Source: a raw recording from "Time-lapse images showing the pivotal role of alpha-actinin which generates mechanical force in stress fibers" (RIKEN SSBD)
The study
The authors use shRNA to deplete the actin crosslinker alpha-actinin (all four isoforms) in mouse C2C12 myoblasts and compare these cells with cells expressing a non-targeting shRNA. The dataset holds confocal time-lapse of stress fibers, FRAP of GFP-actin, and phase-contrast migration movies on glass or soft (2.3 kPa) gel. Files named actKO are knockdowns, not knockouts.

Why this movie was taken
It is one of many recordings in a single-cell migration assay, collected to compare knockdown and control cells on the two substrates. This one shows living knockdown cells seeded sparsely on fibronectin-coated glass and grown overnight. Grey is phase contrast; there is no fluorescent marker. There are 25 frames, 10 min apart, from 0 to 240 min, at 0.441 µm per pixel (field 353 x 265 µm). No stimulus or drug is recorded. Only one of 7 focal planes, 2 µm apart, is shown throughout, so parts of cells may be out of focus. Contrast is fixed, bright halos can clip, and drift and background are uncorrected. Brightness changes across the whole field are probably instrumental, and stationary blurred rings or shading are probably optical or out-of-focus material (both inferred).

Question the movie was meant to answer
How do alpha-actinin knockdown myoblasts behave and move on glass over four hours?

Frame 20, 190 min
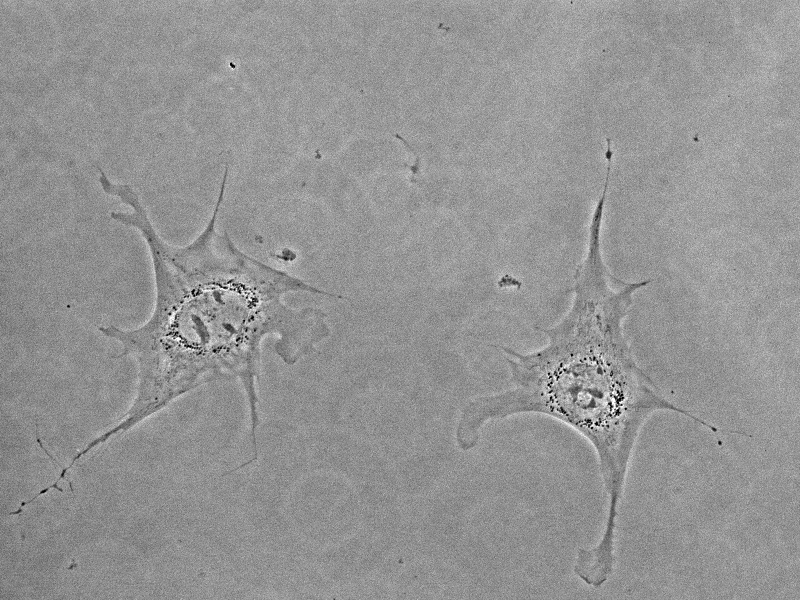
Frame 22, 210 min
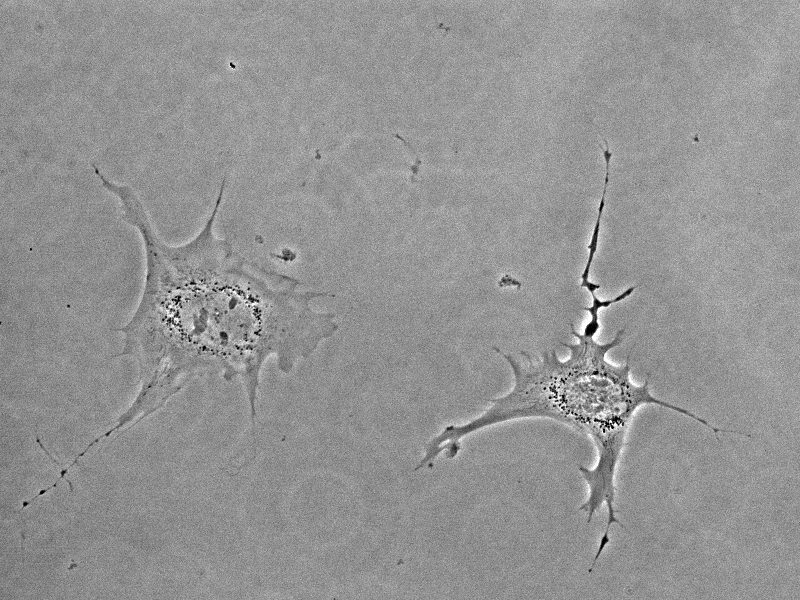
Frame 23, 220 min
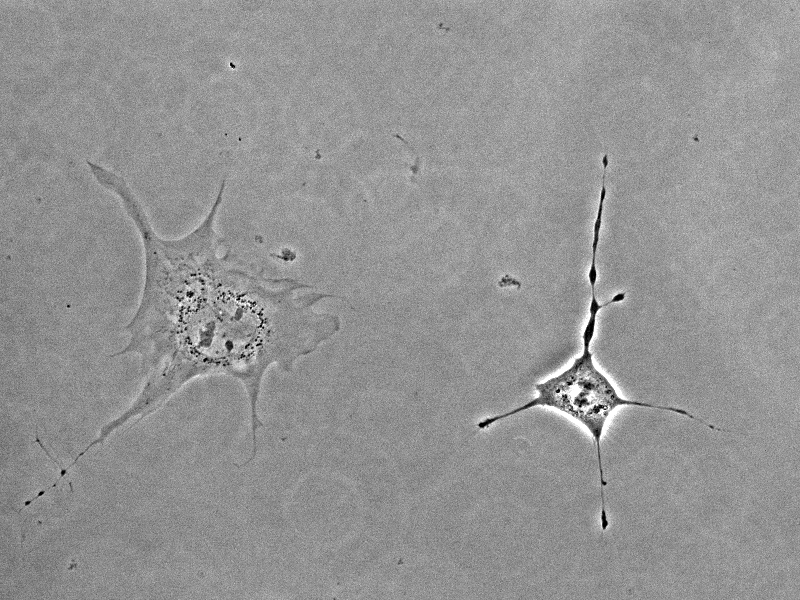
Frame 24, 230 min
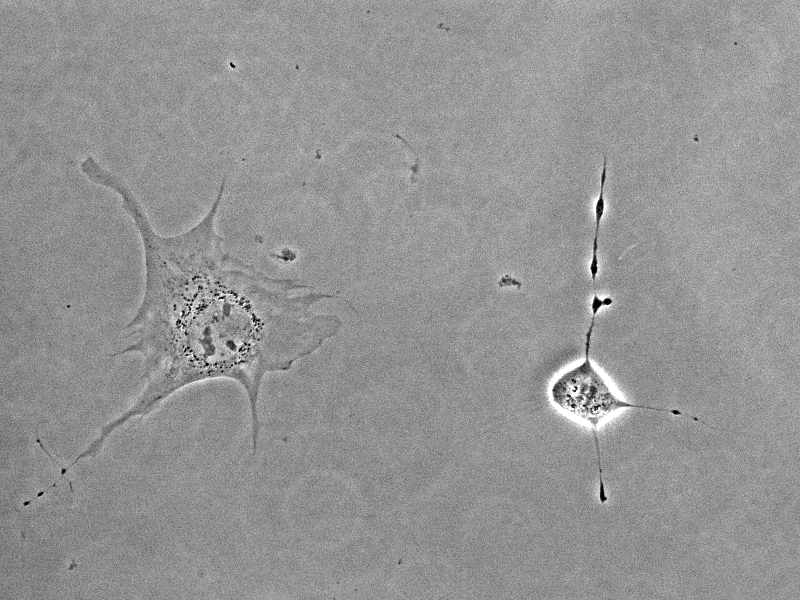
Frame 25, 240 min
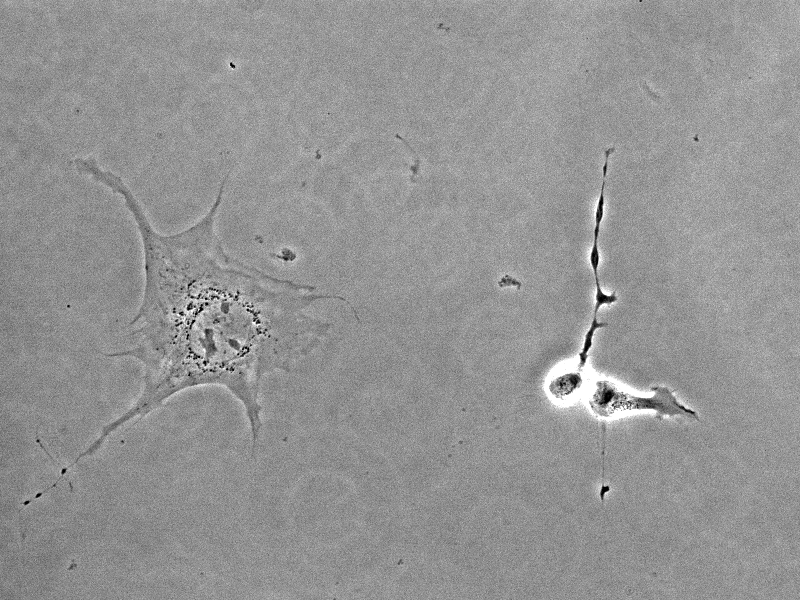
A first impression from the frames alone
The daughter with a thread at its pole respreads at once, while threads beside the cleft are not respread over. Seen: at 240 min the daughters lie side by side along a nearly horizontal axis. The right thread leaves the outer pole of one daughter, which has already spread about 35 µm along that line. The upper strand meets the compact daughter near the cleft, and the lower thread meets the spread daughter on its flank. The left arm, which would have lain at the compact daughter's pole, was lost by 230 min. This may resolve the puzzle in the summary: where a thread sits relative to the division axis, not whether it exists, may decide which daughter respreads first. Known: cells often begin respreading at their poles while the equator contracts, and daughters respread along retraction fibers. Inference: losing one polar anchor before anaphase makes the daughters unequal. This is a single division.

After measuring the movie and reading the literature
Newborn cell respreads first along its leftover thread
In the one cell division filmed here, one daughter had spread about 32 µm along the course of a thin leftover thread within ten minutes while its sister stayed round, but a single last frame cannot show that the thread or its position caused this.

The decisive tests could not be run: there is one division, one frame after it, no control division and no thread cutting. What follows describes 1 of 1 completed division in six movies.

An alpha-actinin-depleted myoblast divides at the very end of the movie. At 230 min it is one rounded body with three threads; at 240 min it is two daughters. One is small, round and strongly haloed. The other has pushed a flat fan along the course of the thread at its outer end, advancing about 32 µm in at most ten minutes and covering about 438 µm² against about 117 µm² (hand outlines). Drift is at most 0.15 px, so the change is real. The single plane and clipped halos could exaggerate the sister's smallness, but not create the fan.

The geometry is broadly as described. The right thread lies 2-22° from the division axis, depending on how the axis is drawn; the upper strand 69-88°, beside the cleft; the lower thread 54-74°, on the spread daughter's flank.

Evidence cuts both ways. Against the proposed rule, the upper strand's base roughly doubled in width from 230 to 240 min and grew side spikes, so it cannot simply be scored as 'not respread over'. The lost left arm had pointed 41-54° off axis and was not clearly polar. The spread daughter has two threads and the compact one has one, so number and position are confounded. For the rule, the lower thread stayed thin and its end moved only about 1.3 µm in the last interval, so it was nearly fixed yet had no fan; and the whole upper strand darkened somewhat, so its base may show bead movement or focus and not refilling.

None of five other movies shows a completed division; rounding cells in two knockdown movies appear to die (death inferred).

The ordinary reading suffices. Retraction fibres are described as a memory of the mother's shape that guides respreading, and unequal respreading has been measured and linked to broken or missing fibres and tilted divisions (PMC7614879). Fibre tips largely stay in place in mitosis (PMC10165398). A tilted division or a few minutes' lag could give the same last frame.

The papers read do not sort fibres by angle to the division axis. That idea is open, but gets little weight here. The probable source paper (Katsuta et al. 2023) could not be read.

Verdict: unequal respreading along a surviving polar thread is seen once; a new case of a known kind; cause and the angle rule are untested.

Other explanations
1. Tilted division: the compact daughter sits higher or is less attached. For: small and round with a wide clipped halo (whole-frame saturated pixels 1280 to 2129, frames 24 to 25); tilt with unequal respreading is documented. Against: both daughters are fairly sharp in this plane. Not tested; about 40% as a contributor.
2. Polar cortex relaxes first and the lamella only happens to meet the thread. For: actomyosin leaves the poles at mitotic exit (abstract of PMC8490981). Against: no lamella at the compact daughter's free pole. About 25%.
3. Number or firmness of anchors, not angle: two threads against one. Against firmness: the lower thread was nearly fixed from 230 to 240 min yet has no fan. About 30% as a contributor.
4. Timing: the compact daughter and upper strand are simply minutes behind, and the movie ends. The upper strand's thickening fits this. About 35%.
5. Alpha-actinin knockdown effect: no control division, untestable. About 10%.
6. Image artefact: drift is excluded. Single-plane choice and halo clipping could exaggerate the compact daughter's smallness and the strand's darkening, but could not create a 32 µm lamella. Rivals overlap and do not sum to 100%.

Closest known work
Nearest: PMC7614879 (Ganguli et al. 2023, opened), MCF10A cells. Same: retraction fibres as a memory of the mother's shape guiding daughter respreading; unequal respreading of two daughters (area ratio 2 or more) scored in live bright-field movies; fewer or broken fibres linked to it; replated control cells without fibres divide more unequally. Differs: oncogenic Ras and out-of-plane tilt are studied; the passages read do not sort fibres by angle to the division axis. Left as new: only that angle idea, untested here.
PMC10165398 (opened in passages): mitotic fibre tips largely stay in place and guide respreading; tips slide in detaching interphase cells. No daughter comparison in the passages read.
PMC4949487 (opened in passages): HeLa; states that retraction fibres dictate the pattern of daughter spreading and reports unequal adhesion of the two daughters on high fibronectin. Concerns adhesions under the cell body.
PMC8490981 (abstract only): actomyosin lost from poles at mitotic exit.
PMC10104879 (opened in passages): mitotic integrins; no comparison of daughters in the passages read.
Cramer & Mitchison 1993 (PMC2119576) was not in the collection and Dix et al. 2018 was not opened; both known only as citations.

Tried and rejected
Drift as the cause of the 32 µm advance (rejected). The left arm as a clear polar anchor (41-54° off axis). 'Cleft-side threads unchanged' as a general statement (upper strand thickens). My own objection that the lower thread was slipping during respreading: largely withdrawn, as it moved only about 1.3 µm from 230 to 240 min. Replication in other movies (no completed division). Positive control for the thread measure: it finds the visible right lamella (dark pixels 44 to 345) and gives 0 in empty areas of frames 24 and 25; a separate, simpler threshold gave 37 px in one empty area of frame 22. Not done: outlines by a second method, anaphase timing, daughter volume. A last search on polar lamellipodia could not run.

